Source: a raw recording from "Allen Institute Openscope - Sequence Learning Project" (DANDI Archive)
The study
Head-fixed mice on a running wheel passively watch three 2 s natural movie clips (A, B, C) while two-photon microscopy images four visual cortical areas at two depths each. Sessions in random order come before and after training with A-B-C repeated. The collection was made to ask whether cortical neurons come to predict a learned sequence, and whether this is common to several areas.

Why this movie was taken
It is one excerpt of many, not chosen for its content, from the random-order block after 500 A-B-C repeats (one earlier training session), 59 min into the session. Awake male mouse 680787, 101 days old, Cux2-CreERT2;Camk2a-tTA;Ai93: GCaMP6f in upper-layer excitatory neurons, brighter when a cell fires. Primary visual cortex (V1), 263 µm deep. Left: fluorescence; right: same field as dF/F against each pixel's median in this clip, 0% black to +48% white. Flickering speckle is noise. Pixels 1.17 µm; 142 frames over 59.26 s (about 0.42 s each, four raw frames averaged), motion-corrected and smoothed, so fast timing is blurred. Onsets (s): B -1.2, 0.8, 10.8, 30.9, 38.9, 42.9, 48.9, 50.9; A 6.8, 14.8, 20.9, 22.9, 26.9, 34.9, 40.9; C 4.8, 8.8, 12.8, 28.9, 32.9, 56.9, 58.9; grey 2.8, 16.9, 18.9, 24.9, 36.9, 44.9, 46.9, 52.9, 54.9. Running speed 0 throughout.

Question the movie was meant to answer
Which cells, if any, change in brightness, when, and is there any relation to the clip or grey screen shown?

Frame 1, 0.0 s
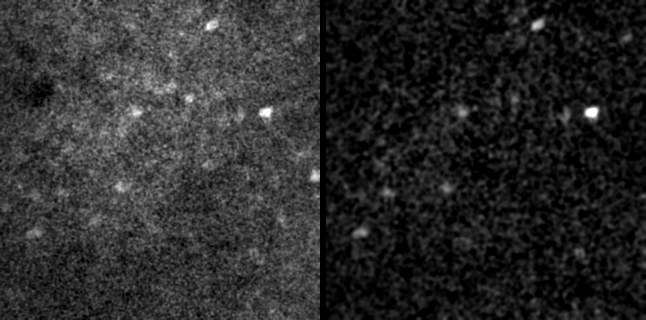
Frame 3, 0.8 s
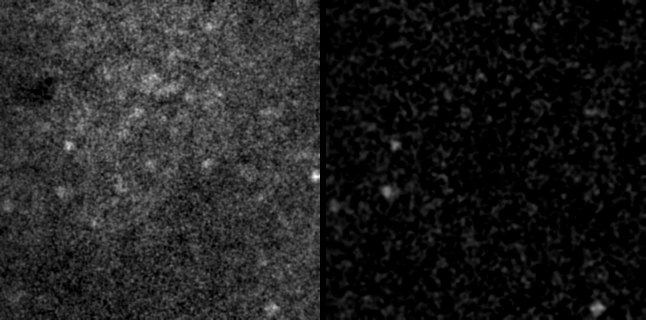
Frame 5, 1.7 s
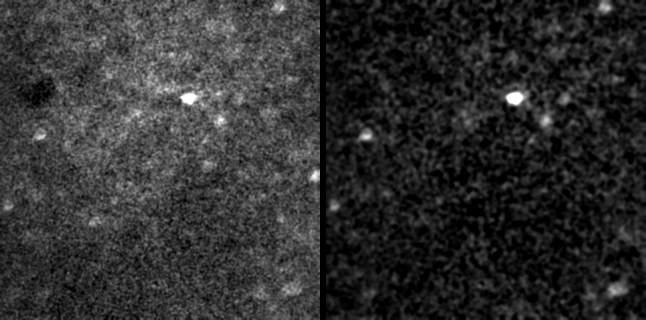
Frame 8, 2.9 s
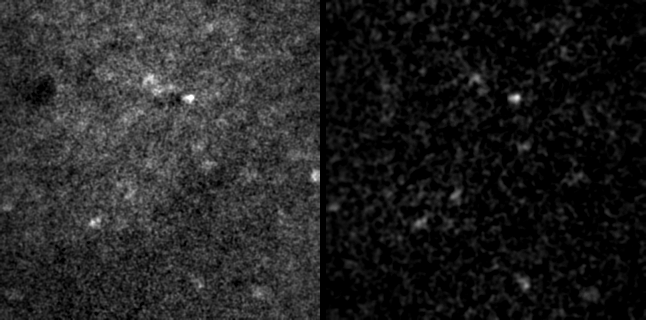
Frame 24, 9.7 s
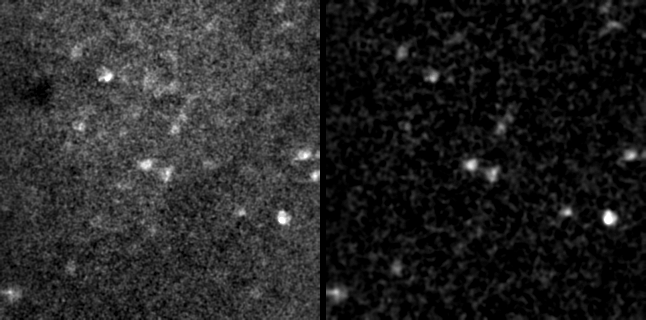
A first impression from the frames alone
Background signal swells in the middle of every B clip and drops at its end, more reliably than any single cell. Seen: the dF/F background is raised in displayed frames 0.8-1.5 s into all eight B showings (0.0, 1.7, 11.8, 31.9, 39.9-40.3, 43.7-44.1, 50.4, 52.1 s) and low near or just after B ends (0.8, 2.9, 32.8, 45.0, 53.0 s). It also rises in some A frames (15.1, 24.0, 28.2 s) and is very low in several grey frames. The notes treated each dip separately, often as possible focus shift; the recurrence at one clip phase argues for a stimulus-linked cause. The swell occurs in the first two Bs, when the main B cell was silent, so that cell's silence need not mean B failed to drive the tissue. Inference: pooled axonal and dendritic drive, but monitor light leaking into the detector could mimic it.

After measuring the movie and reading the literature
Background between cells brightens during movie clip B
In one mouse's primary visual cortex the faint glow between the cell bodies rose during all seven showings of movie clip B that could be measured, and again in six of six two days later; in the first recording it cannot be screen light alone, but screen light or out-of-focus light may supply up to about half of it.

The decisive test for screen light, with clip luminance or the laser off, could not be run, and the vessel test that stands in for it succeeded in this movie but not in the repeat.

Between cortical cell bodies lies neuropil, a mesh of axons and dendrites whose pooled calcium signal appears as a diffuse glow. The first reader saw this glow swell in every clip B and drop at its end.

The swell is real. With active cells masked, the background swells in 7 of 7 B showings measurable from their start, against 3/7 A, 4/6 C and 5/9 grey; no circular time shift of 132 gives as large a difference. It amounts to about 2% of the raw value, covers the field, persists far from active cells, and is unrelated to motion. The drop also occurs when no grey screen follows. The same V1 field two days later shows it in 6 of 6. The other four movies, in other areas or mice, do not repeat it cleanly, so the claim covers one field of one mouse. The claim that it beats every cell is a near tie.

Is it neural? Uniform stray light adds equally to dim tissue, bright tissue and vessel. Here the change grows with tissue brightness, and the vessel changes by 0.32 of the tissue where stray light predicts 0.73. The part scaling with brightness is positive in 7 of 7 Bs. So screen light cannot be the whole effect in this movie.

Much counts against a purely neural, B-specific reading. The vessel also swells, in 7 of 7 and 6 of 6 Bs. In the repeat the vessel ratio, 0.62 (0.45-0.83), includes the stray-light prediction of 0.70, and the brightness-scaled part is B-positive in only 3 of 6, with A larger. Up to about half of the change is uniform. The uniform part shares its clip time course with three other mice, while the brightness-scaled part does not agree across mice. One PM movie has almost the same change in dim and bright tissue, as a leak would give. Out-of-focus neuropil also looks uniform, and a known vessel spill of about 0.6 (PMC5519560) would explain the vessel without any leak. Subtracting the other mice's uniform profile leaves 20.3 of 22.7 units.

Neuropil as the larger part is therefore an inference at about 65%. Reliable, field-wide visual neuropil is already known for gratings (PMC5519560). Left as new is a clip time course in one field. Learning and prediction are untested. The practical message is caution: background and dF/F here may contain clip-locked added light.

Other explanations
1. Monitor light as SOLE cause in the main movie, about 7%: against it, vessel ratio and brightness scaling. For the repeat alone it is not excluded.
2. Monitor light as a CONTRIBUTOR, about 65%: the main movie's uniform part correlates with the uniform A/B/C profile of three other mice (r 0.56, shuffle p <0.0005); the vessel trace does so weakly (r 0.18, p 0.03). One PM movie has a nearly flat slope (0.82-0.91 for F 880-1233), as a leak gives. Against a large share: that template peaks earlier (0.6 s, against 1.0-1.4 s), and removing it leaves 20.3 of 22.7 units, though a leak with another time course would escape this.
3. Out-of-focus neuropil or crosstalk from the paired plane: likely the other source of the uniform part; cannot be separated here.
4. Halo of active B cells, 5%: effect persists far from cells.
5. Motion or focus, 3%.
6. Arousal or pupil locked to the clip: untested; running speed 0.
7. Learned sequence prediction: untested; order is random, no pre-training movie.

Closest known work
Nearest, PMC5519560 (opened at passages): V1 layer 2/3 neuropil responses to gratings are more reliable than cells (Fano factors 5-20 times smaller) and coherent over at least 200 µm; small-vessel lumens typically carried 0.6 of the surrounding neuropil signal, so a residual in our vessel needs no light leak. Same: visually driven, field-wide, reliable neuropil. Different: gratings, OGB/GCaMP6s. What is left as new is only the natural-clip time course in one field, with a possible light share.
PMC8397750 (opened at passages): V1 cells with repeated natural movies; neuropil is subtracted, no clip-phase neuropil result in the passages read.
PMC10192216 (not opened; abstract): another OpenScope dataset, somata and apical dendrites.
PMC12893793 (not opened; abstract): mouse visual cortex encodes mean luminance.

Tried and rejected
- Added light alone: rejected for the main movie, not for the repeat.
- Motion, focus, saturation, cell halo: rejected. Registration failed on a library argument in a check and was rerun in a check.
- A following grey screen as the cause of the drop: not the whole cause, since the drop also occurs before A, B and C.
- Processing: four raw frames averaged and smoothing blur timing by about 0.4 s and can hide line-wise screen banding, but cannot create locking to B. The fixed contrast clips dim pixels (37% of samples in the vessel core), which shrinks vessel changes; predictions were corrected for this by simulation. dF/F against the clip median is not used in the tests. The dF/F panel cuts values at 0, so noise can make a small rise look larger there. The excerpt is one minute with seven full Bs.
- The offset used for 'zero photon signal' comes from a noise-against-brightness fit on compressed, smoothed video, so the share 'up to about half' is approximate.
- Many tests, no formal correction.

